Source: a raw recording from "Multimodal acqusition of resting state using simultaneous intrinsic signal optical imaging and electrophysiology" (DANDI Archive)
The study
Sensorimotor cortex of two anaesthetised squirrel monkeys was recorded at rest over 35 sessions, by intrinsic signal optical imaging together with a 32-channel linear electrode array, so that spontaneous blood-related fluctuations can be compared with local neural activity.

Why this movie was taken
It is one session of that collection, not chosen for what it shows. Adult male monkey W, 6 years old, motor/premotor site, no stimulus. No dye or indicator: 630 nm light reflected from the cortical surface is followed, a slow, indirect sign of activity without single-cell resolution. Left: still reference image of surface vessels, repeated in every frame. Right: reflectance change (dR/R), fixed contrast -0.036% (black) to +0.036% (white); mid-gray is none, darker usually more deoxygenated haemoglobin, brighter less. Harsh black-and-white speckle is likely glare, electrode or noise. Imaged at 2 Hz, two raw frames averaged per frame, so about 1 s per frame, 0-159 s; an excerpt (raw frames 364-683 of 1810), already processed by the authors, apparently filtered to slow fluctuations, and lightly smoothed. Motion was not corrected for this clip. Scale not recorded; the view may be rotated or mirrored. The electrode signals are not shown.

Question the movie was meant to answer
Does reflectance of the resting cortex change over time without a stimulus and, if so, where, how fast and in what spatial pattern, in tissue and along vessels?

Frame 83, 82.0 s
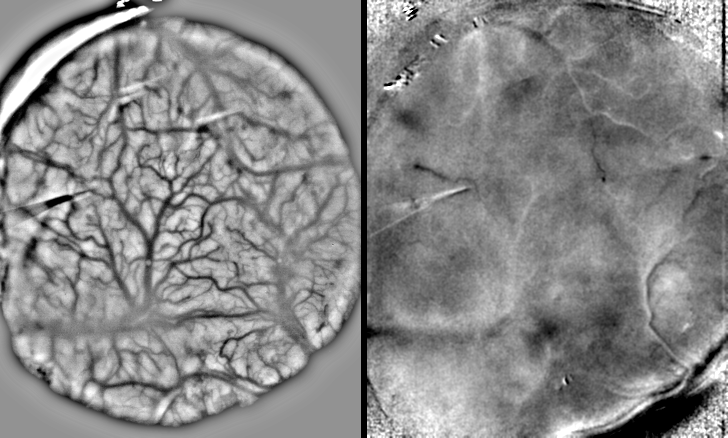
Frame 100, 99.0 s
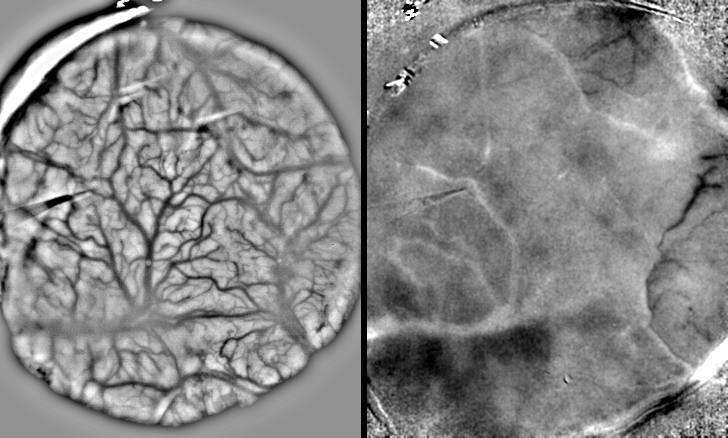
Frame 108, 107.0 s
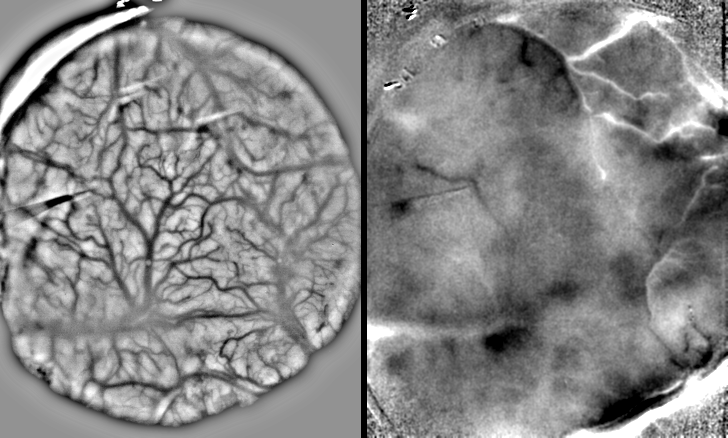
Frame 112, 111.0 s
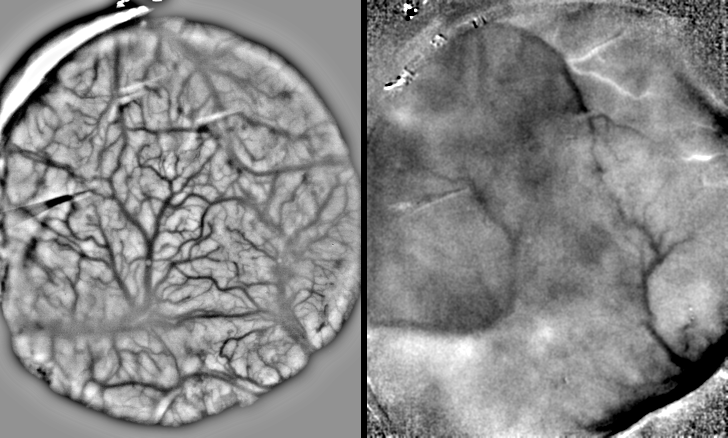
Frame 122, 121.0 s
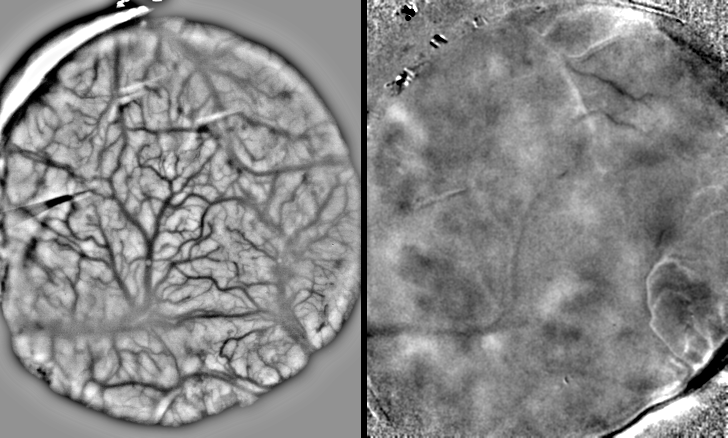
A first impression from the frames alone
Two tributaries of one vein carry opposite signals, and the vessel below the Y shows matching side-by-side bright and dark stripes: possible unmixed laminar streams. Frames: at 145-147 s the central-side tributary is dark and the jagged one strongly bright. Below the Y, the vessel is bright on the enclosed-territory side and dark on the central side. At 81-86 s and 127 s the arrangement is reversed: the central flank is bright and the enclosed-side flank and arm are dark. The notes put these paired flanks down to movement. Established: converging venous streams can stay side by side for some distance under laminar flow. Inference: the two flanks may be blood from two beds with different oxygenation. This would explain why connected segments look out of phase. Counter-evidence: at 134 s the flanks do not match the tributaries cleanly, and at 154-159 s paired flanks appear while both tributaries are dark, so movement must account for part of it.

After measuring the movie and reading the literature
Two blood streams may share one vein unmixed
Below a junction of two surface veins in one resting monkey's brain, each side of the shared vein followed the slow brightness changes of the branch feeding that side in two of four sessions, as if two blood streams ran side by side without fully mixing; other sessions and a second monkey gave partial support.

What would decide the matter cannot be run here: there is one wavelength, no dye, no flow measurement and no raw frames to register. What follows is a spatial and temporal match, not a measurement of flow.

Below a Y in a surface vein of monkey W, frames 144-150 show a dark central tributary, a bright jagged one, and a trunk with a dark central stripe beside a bright one; in frames 82-86 the order is reversed. Over 60 px the central flank follows the central tributary (r 0.38-0.65) and the other flank the jagged one (0.62-0.66), with no cross-match above 0.12 in size. Pooled, the side difference follows the tributary difference at 0.76, against a shift maximum of 0.49. With local motion and both neighbouring tissues removed it is 0.70, though the central tributary's own share is only just significant (p 0.049). At low Reynolds number, converging streams stay beside each other before blending (established; device version). That is my explanation, at about 70%.

The count limits it. Both tributaries are lateralised in 2 of 5 testable movies, this one and 16217860, at the same Y of the same animal. In 16217878 only the jagged tributary is lateralised, and in 16217874 the combined test passes (0.31) but neither tributary does alone. Another junction in the second monkey gives 0.32-0.40, with two of four segments above p 0.05 after motion removal. A sixth movie had no clearly usable junction. One lane against an otherwise mixed trunk would fit 16217878 as well.

Movement is real: it explains 27% of fine detail near frame 155 and about 4% at the median frame. A parallel control vein also has a side difference that correlates with J-C (0.70), at a quarter of the amplitude. It lies below another Y, so this may be streaming or shared movement; I cannot tell. The stills used to model motion are contrast-stretched, so correction may be incomplete.

Downstream, the match is no longer significant at 70-95 px after motion removal in this movie or in 16217860. Mixing would do this, but so would poorer measurement. Lags are mostly 0-2 s in the direction of flow, but the main movie's enclosed flank leads its tributary by 1 s. Filtering, averaging and the 160 s excerpt do not create a side-specific match but leave few independent cycles.

The dataset record is silent, no source paper was found, and ten searches found no tributary-matched lanes in a resting cortical vein. The principle is old; the case is new at most. If right, a trunk vein is not one signal source, and connected segments may look opposed because different lanes were sampled.

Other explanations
1. Sub-pixel movement of a dark vein (sole cause about 10%; contributor near certain). For: frame 155 is motion-dominated; a parallel control vein's side difference correlates with this trunk's (0.57) and with J-C (0.70), at 0.26 of the amplitude; a control at the top vessel gives 0.30 with J-C. Against: global motion explains 13-23% of the side difference in the main movie's first 60 px, up to 27% in 16217860 and 2-8% in 16217878; the match survives global and local motion removal. The control vein lies below another Y, so its 0.70 may itself be streaming or shared signal; undecided. 
2. One tributary's stream with the rest of the trunk mixed, that is one lane and not two (about 10%). Fits 16217878 best and 16217874 partly. 
3. Two separate vessels side by side (about 7%). Against: the sharp still of 16217874 shows one wide trunk; unfused veins are not excluded. 
4. Spill-over from tissue (about 3%). Against: at frame 146 the enclosed tissue is dark beside a bright stripe; tissue-partial r 0.66, 0.71, 0.26, 0.75.
5. Processing: the authors' apparent slow filter, two-frame averaging, 0.7 px smoothing and clipped 8-bit display cannot by themselves assign each flank to its tributary, but they blur lane edges, shape lags and reduce independent samples; only one 160 s excerpt of about 905 s was seen per session (inference).

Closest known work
Nearest opened: PMC5517621, in part: two fluids meeting at a confluence form stable parallel flows and, if miscible, mix later by diffusion. Same: side-by-side streams below a junction. Differs: microfluidic device, no blood, vein or brain. PMC10126115, opened in part: says laminar flow in venules may add variability to oximetry along vessel depth; differs: retina, no lanes matched to tributaries. PMC3502464 and PMC6707784, opened in part: oxygen imaging of retina and brain; the words searched gave nothing relevant. PMC6756514, opened in part: slow deoxyhaemoglobin fluctuations carried by blood in human fMRI; no lanes. PMC12272202, not opened: macrovascular contribution to resting-state signals. Side-by-side streams in retinal veins and red and dark streams in human cortical veins are recalled from memory only. What is left as new: tributary-matched lanes in a resting primate cortical vein seen without dye; no such report in ten searches.

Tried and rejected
Centroid separation as a test: right order but unstable null. Movement as the sole cause: unlikely after global and local motion removal, kept as contributor. A clean two-lane pattern in every session: rejected. Separate lanes beyond about 70 px: not established. Motion models use a contrast-stretched, sometimes misaligned still and explain little variance locally (1-9%), so they may under-correct. One paper request used a mistyped id and gave an unrelated paper.

